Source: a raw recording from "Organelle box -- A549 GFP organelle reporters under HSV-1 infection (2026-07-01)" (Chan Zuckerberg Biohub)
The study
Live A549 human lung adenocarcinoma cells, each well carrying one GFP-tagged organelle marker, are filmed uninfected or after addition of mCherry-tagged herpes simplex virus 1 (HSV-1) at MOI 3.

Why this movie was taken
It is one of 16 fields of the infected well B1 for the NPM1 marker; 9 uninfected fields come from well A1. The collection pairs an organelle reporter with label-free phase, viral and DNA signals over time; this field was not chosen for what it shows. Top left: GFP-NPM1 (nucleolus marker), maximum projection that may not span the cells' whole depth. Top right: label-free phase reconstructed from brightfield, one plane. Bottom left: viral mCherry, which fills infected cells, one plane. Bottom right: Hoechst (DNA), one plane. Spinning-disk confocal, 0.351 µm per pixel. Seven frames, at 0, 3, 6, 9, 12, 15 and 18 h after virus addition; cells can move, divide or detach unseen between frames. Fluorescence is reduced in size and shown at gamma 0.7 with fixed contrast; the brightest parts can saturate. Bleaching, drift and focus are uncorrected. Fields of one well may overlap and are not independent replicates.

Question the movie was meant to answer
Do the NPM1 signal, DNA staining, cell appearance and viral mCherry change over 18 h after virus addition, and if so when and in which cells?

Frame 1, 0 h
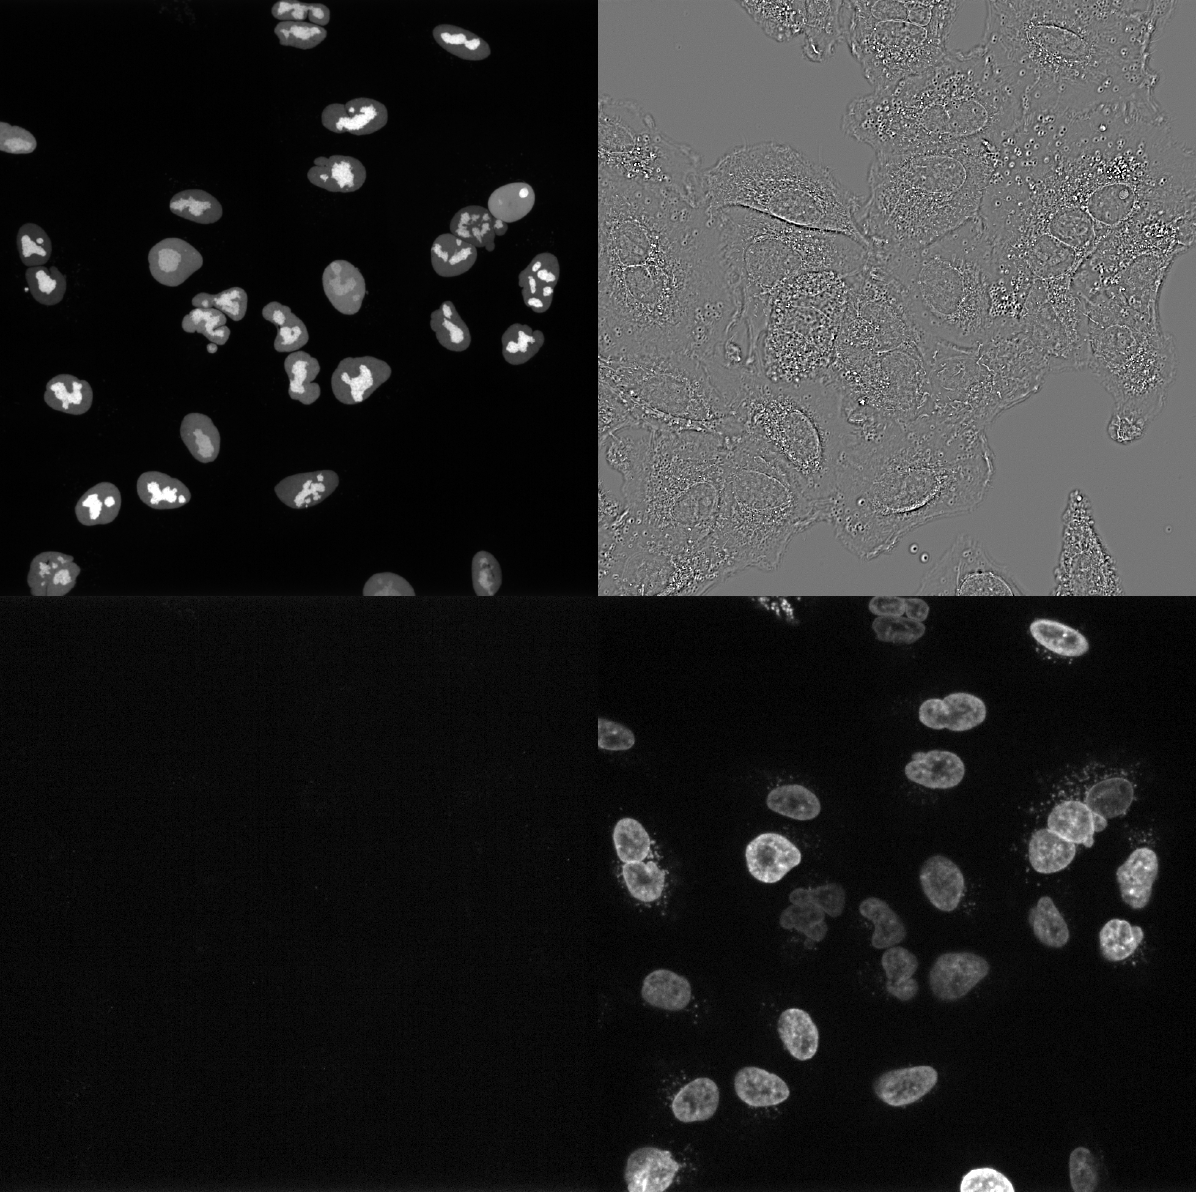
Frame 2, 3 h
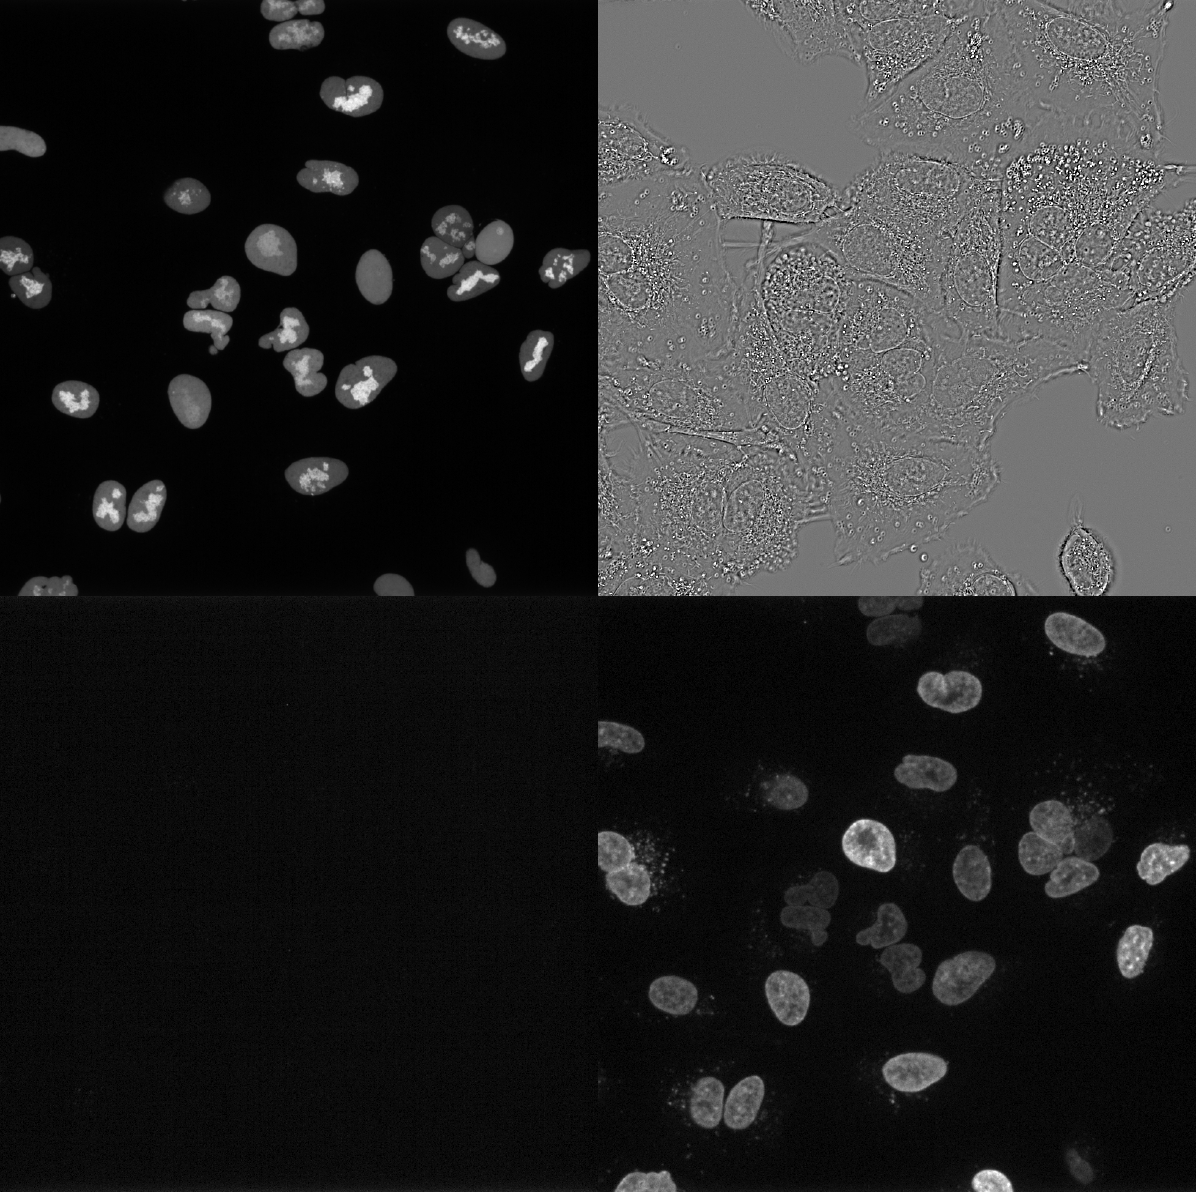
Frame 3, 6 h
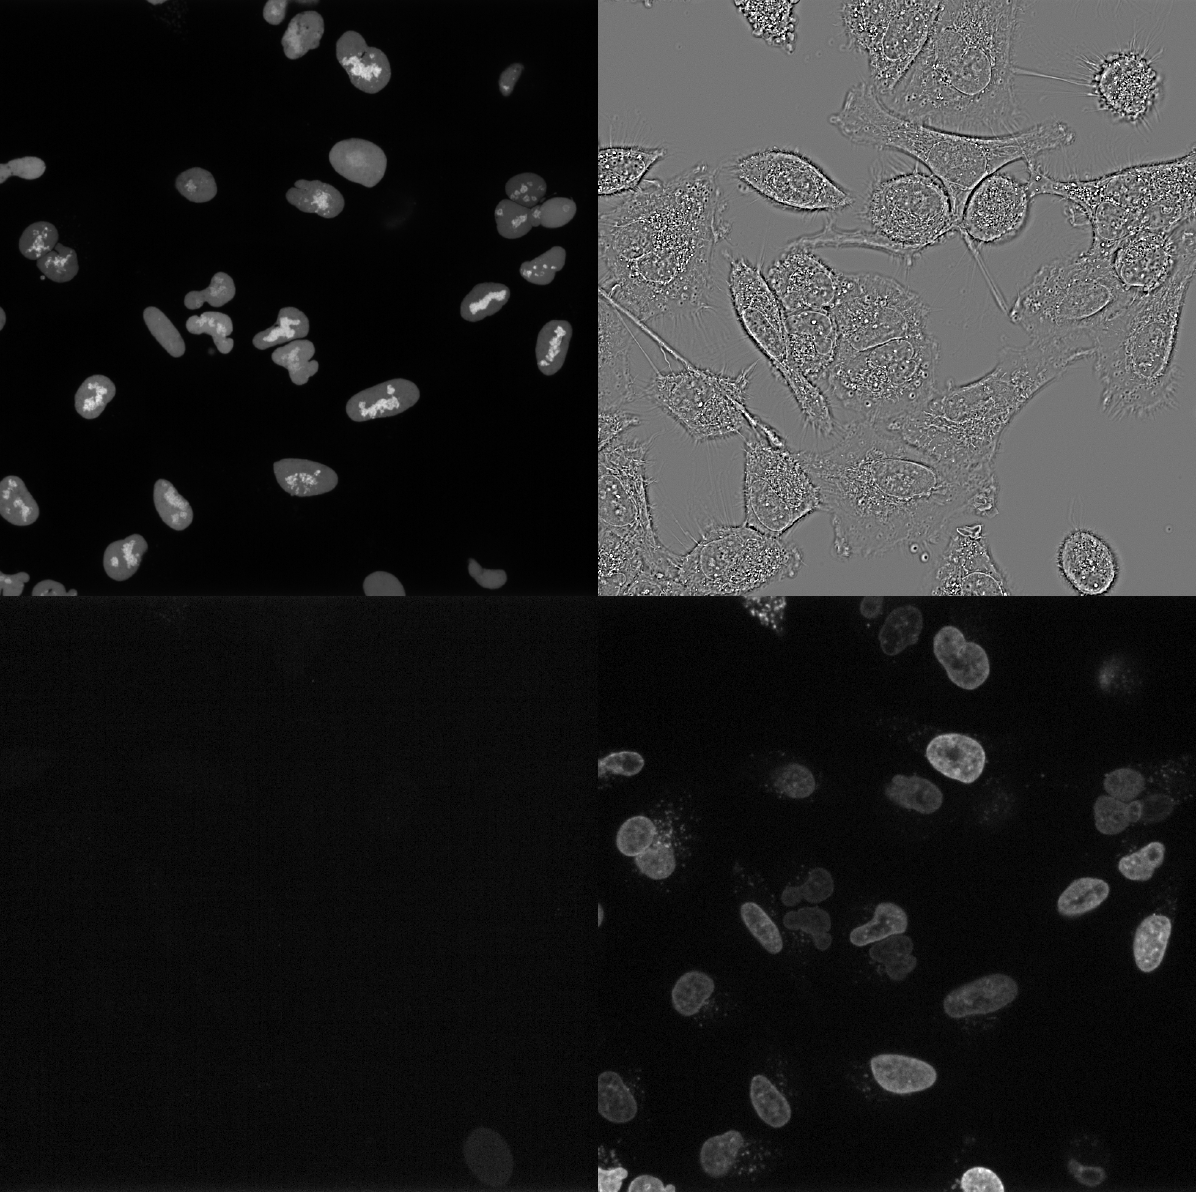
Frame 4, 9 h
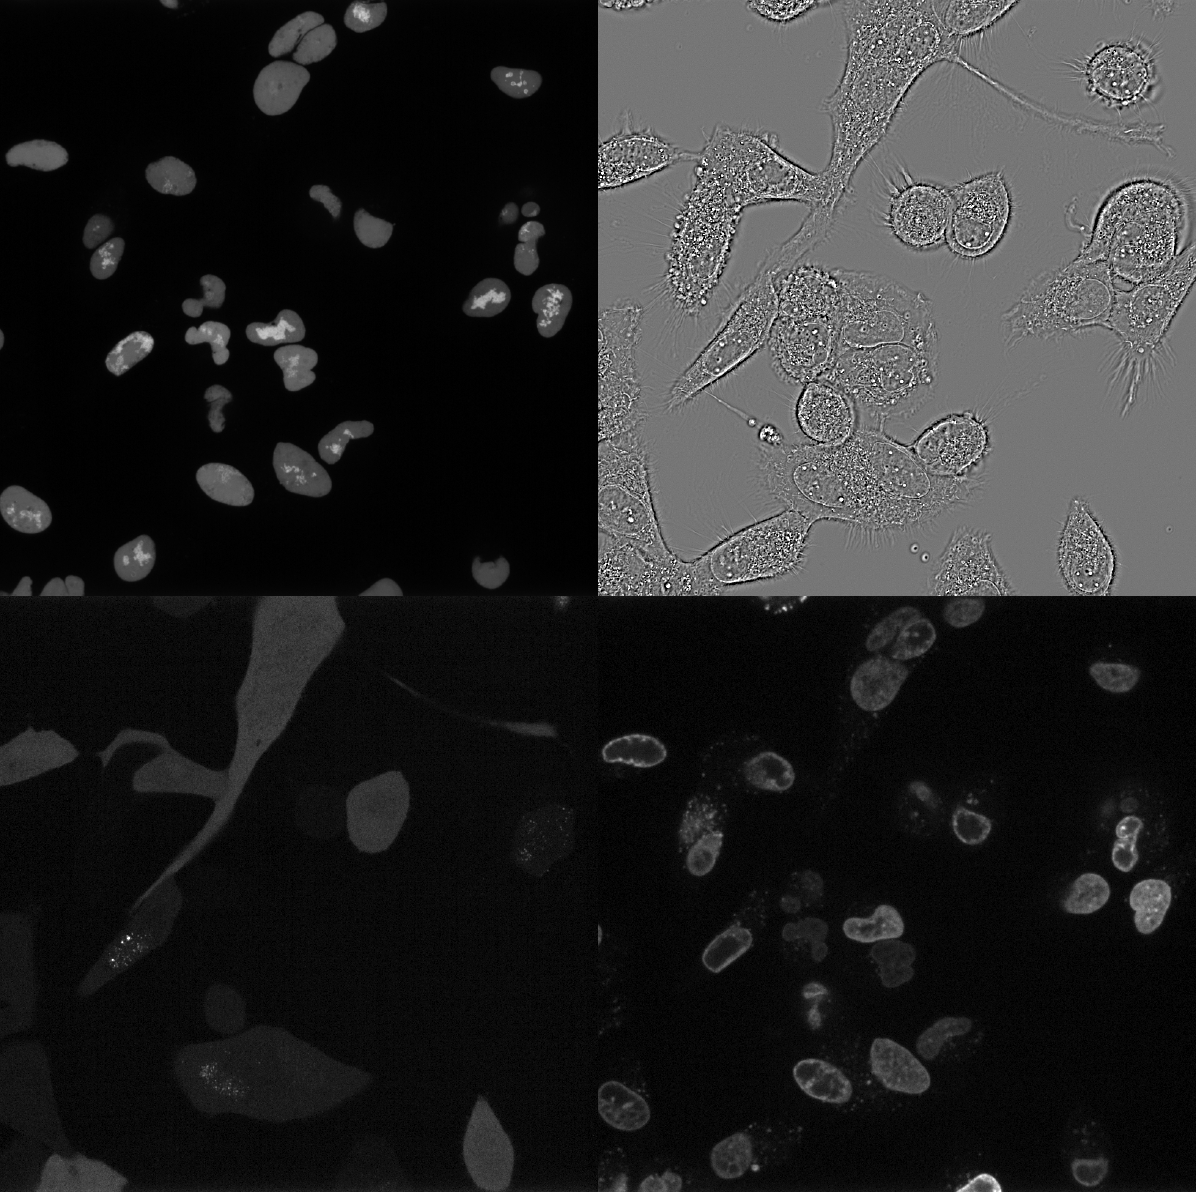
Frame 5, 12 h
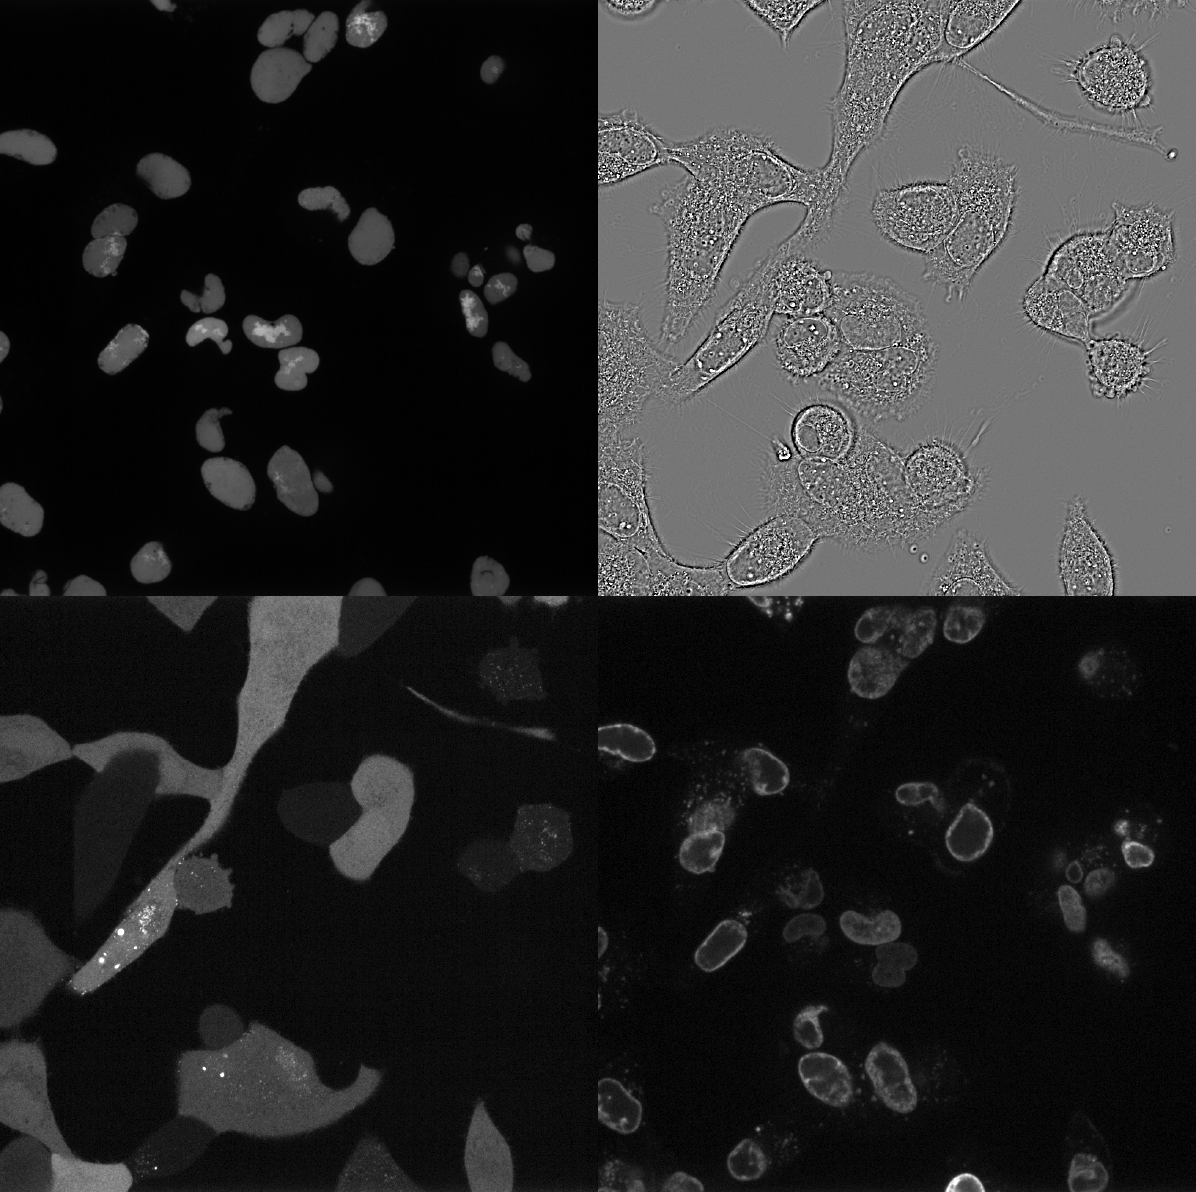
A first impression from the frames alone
NPM1 leaves nucleoli across the field by 3 h, before any detectable viral mCherry. Seen: 21 of 25 matched nuclei lose more than a fifth of nucleolar contrast by 3 h (median 4.3 to 3.0), with nucleolar signal falling while nucleoplasm holds; no cell is mCherry-positive and no Hoechst rim is clear. Uninfected fields stay above 4. Known: UL24 alone can relocate nucleophosmin. Inference: the breadth and speed suggest an incoming-virion or immediate-early effect, or a response to the inoculum, rather than late replication compartments. At MOI 3 about 95% of cells should receive virus if entry is Poisson, which fits the fraction affected.

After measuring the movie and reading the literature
Nucleolar protein starts dispersing before viral reporter appears
In the one well given herpes simplex virus, 41 of 50 matched nuclei lost more than a fifth of the contrast of a tagged nucleolar protein within three hours (2 of 56 in one uninfected well), when only 1 of 75 nuclei showed the virus's red reporter; whether the virus itself or something else in that well caused it is untested.

Missing tests first: there is one infected and one uninfected well, no virus-free or UV-inactivated inoculum and no immediate-early stain. And the one test of cause I could run at 3 h failed: early loss did not significantly predict later mCherry. What follows establishes an event, not its cause.

Nucleophosmin (NPM1, B23) marks the granular part of the nucleolus. In three uninfected fields its bodies stay smooth and about 4.5 times brighter than nucleoplasm over 6 h. In three fields of the infected well they are ragged and dimmer by 3 h. Among automatically paired nuclei, 41 of 50 lost more than a fifth of their contrast by 3 h, against 2 of 56 uninfected; the median fall was about 30% against 3-9%. Nucleolar signal fell while nucleoplasm held, which bleaching would not give, and texture sharpened, which defocus would not give. GFP is a maximum projection that may not span the nucleus, so clipping or shape change could affect the size of the fall. The loss is partial: 15 of 75 infected nuclei had almost no contrast at 3 h, against 1 of 73 at 0 h.

It precedes the detectable reporter. Against uninfected nuclei, 1 of 75 was mCherry positive at 3 h, 19 of 76 at 6 h and 54 of 78 at 9 h. Since a reporter needs expression and maturation time, negative does not mean uninfected (established knowledge).

The later stage belongs to infection: dispersal is near complete by 12-18 h, and at 9 h contrast falls with mCherry (rho -0.53 to -0.76). The early stage is not tied to it: no relation at 3 or 6 h, rho -0.41 (p 0.078) in 19 tracks, and five nuclei still negative at 9 h lost nearly as much as the rest. One followed nucleus with at most marginal mCherry at 18 h lost 30% by 3 h; its neighbour, also marginal, lost 8%. I favour early infection (60-65%, inference) over an inoculum or well effect (25-30%). Infected fields also look slightly altered at 0 h, so the true onset may precede the first frame.

B23 dispersal in HSV-1 is known and UL24 is implicated. The nearest opened study, in fixed HeLa cells, puts marked change after 8-14 h. Only the earlier, partial onset is new, and a quantitative live tag might simply detect what the eye missed; the key B23 paper cited in a check was not opened. A CDK9 route is inference. The decisive test is virus-free and UV-inactivated inoculum, imaged every 15 minutes to 4 h with an immediate-early stain.

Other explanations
1) Inoculum or well effect (medium change, debris or cytokines in the stock, handling): about 25-30%. For: most nuclei affected whatever their later mCherry; one well per condition; record silent on whether A1 got mock inoculum. Of four hand-followed cluster nuclei, A and B (mCherry only from 12 and 15 h) fell to 0.69 and 0.79 of start by 3 h, D (at most marginal mCherry at 18 h, 0.0134) to 0.70. Against: the fourth, C (marginal, 0.0169 at 18 h), fell only to 0.92 and stayed near 3 to 9 h, so the response is not uniform; no recovery; the later stage tracks mCherry. None of this is decisive.
2) UL24 acting early: within the infection reading; implicated in B23 dispersal, not measured here.
3) Replication compartments as the 3 h trigger: disfavoured (no Hoechst rims, 1/75 mCherry positive), not excluded without ICP8; likely contributor after 6-9 h.
4) Bleaching, focus, saturation, display: unlikely. Nucleoplasm does not fall in pairs, texture sharpens, controls share the contrast. Main frame 1 has 624 near-saturated GFP pixels, which would hide rather than create loss.
5) Projection: GFP is a maximum projection that may not span the nucleus. Nucleoli moving partly out of the stack, or cell shape change, could lower contrast in some nuclei; granular breakup in sharp focus across three fields argues against it as the main cause. The 3D stacks were not available, so the 30% is not a mass balance.
6) Infection began before frame 1: not excluded; B4 starts low (3.64) and infected texture is slightly raised at 0 h.
7) Degradation: projected total falls 11-15%, so a contribution is possible.

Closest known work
Nearest opened: PMC2885023 (passages). HeLa, MOI 5, fixed. B23.1 still delineates nucleoli at 7 h and, agreeing with Calle 2008 (not opened), is "not markedly affected until after 8-14 h". Same: HSV-1, B23/NPM1, dispersal late in infection. Differs: live GFP-NPM1 in A549, measurable partial loss by 3 h. What is left as new is only this earlier, partial, quantified onset; their judgement was qualitative and could miss a 30% fall.
- PMC3019417 (opened): UL24 involved in B23 redistribution in infection and sufficient alone; no early time course.
- PMC10535440 (passages): UL24 and nucleolin dispersal in Vero at 18 h; cites Lymberopoulos 2011 on B23, which I did not open and which could report earlier times.
- PMC10374626 (passages): HSV-1 single-cell imaging segmenting nucleoli by C23; no early NPM1 result in passages read.
- PMC12262588 (passages): ICP4-dependent nuclear fluidisation, from 6 h; no NPM1 result in passages read.
- PMC10723795 (passages): CDK9 inhibitors disintegrate the granular component; no virus.
- PMC12548426 (passages): Oropouche virus, Pol II loss and NPM1 redistribution.
- PMC3799718 (passages): CDK9 and Pol II in HSV-1; no nucleolar result in passages.

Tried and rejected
- Bleaching, focus, saturation as main cause: rejected.
- Hoechst dimming at 3 h as an infection sign: not used; x0.64-0.81 infected and 0.78-0.86 control overlap.
- A first mCherry test on nuclear medians gave 3/22 and 6/31 faint positives at 3 h with lower contrast (2.08, 1.82 against 3.42, 3.30). It used quantised values without background subtraction; with subtraction and the control spread it became 0/22, 0/22, 1/31. Very faint early mCherry cannot be wholly excluded.
- Early loss predicting 9 h mCherry: not significant, n=19. Contrast against mCherry within 3 h or 6 h: not significant in any infected field.
- Poisson argument (95% at MOI 3): not discriminating; an inoculum effect would also reach nearly all cells.
- The first reader's 21/25 and 4.3 to 3.0 were not reproduced exactly; 14/17 and 4.7 to 3.3 agree in kind.

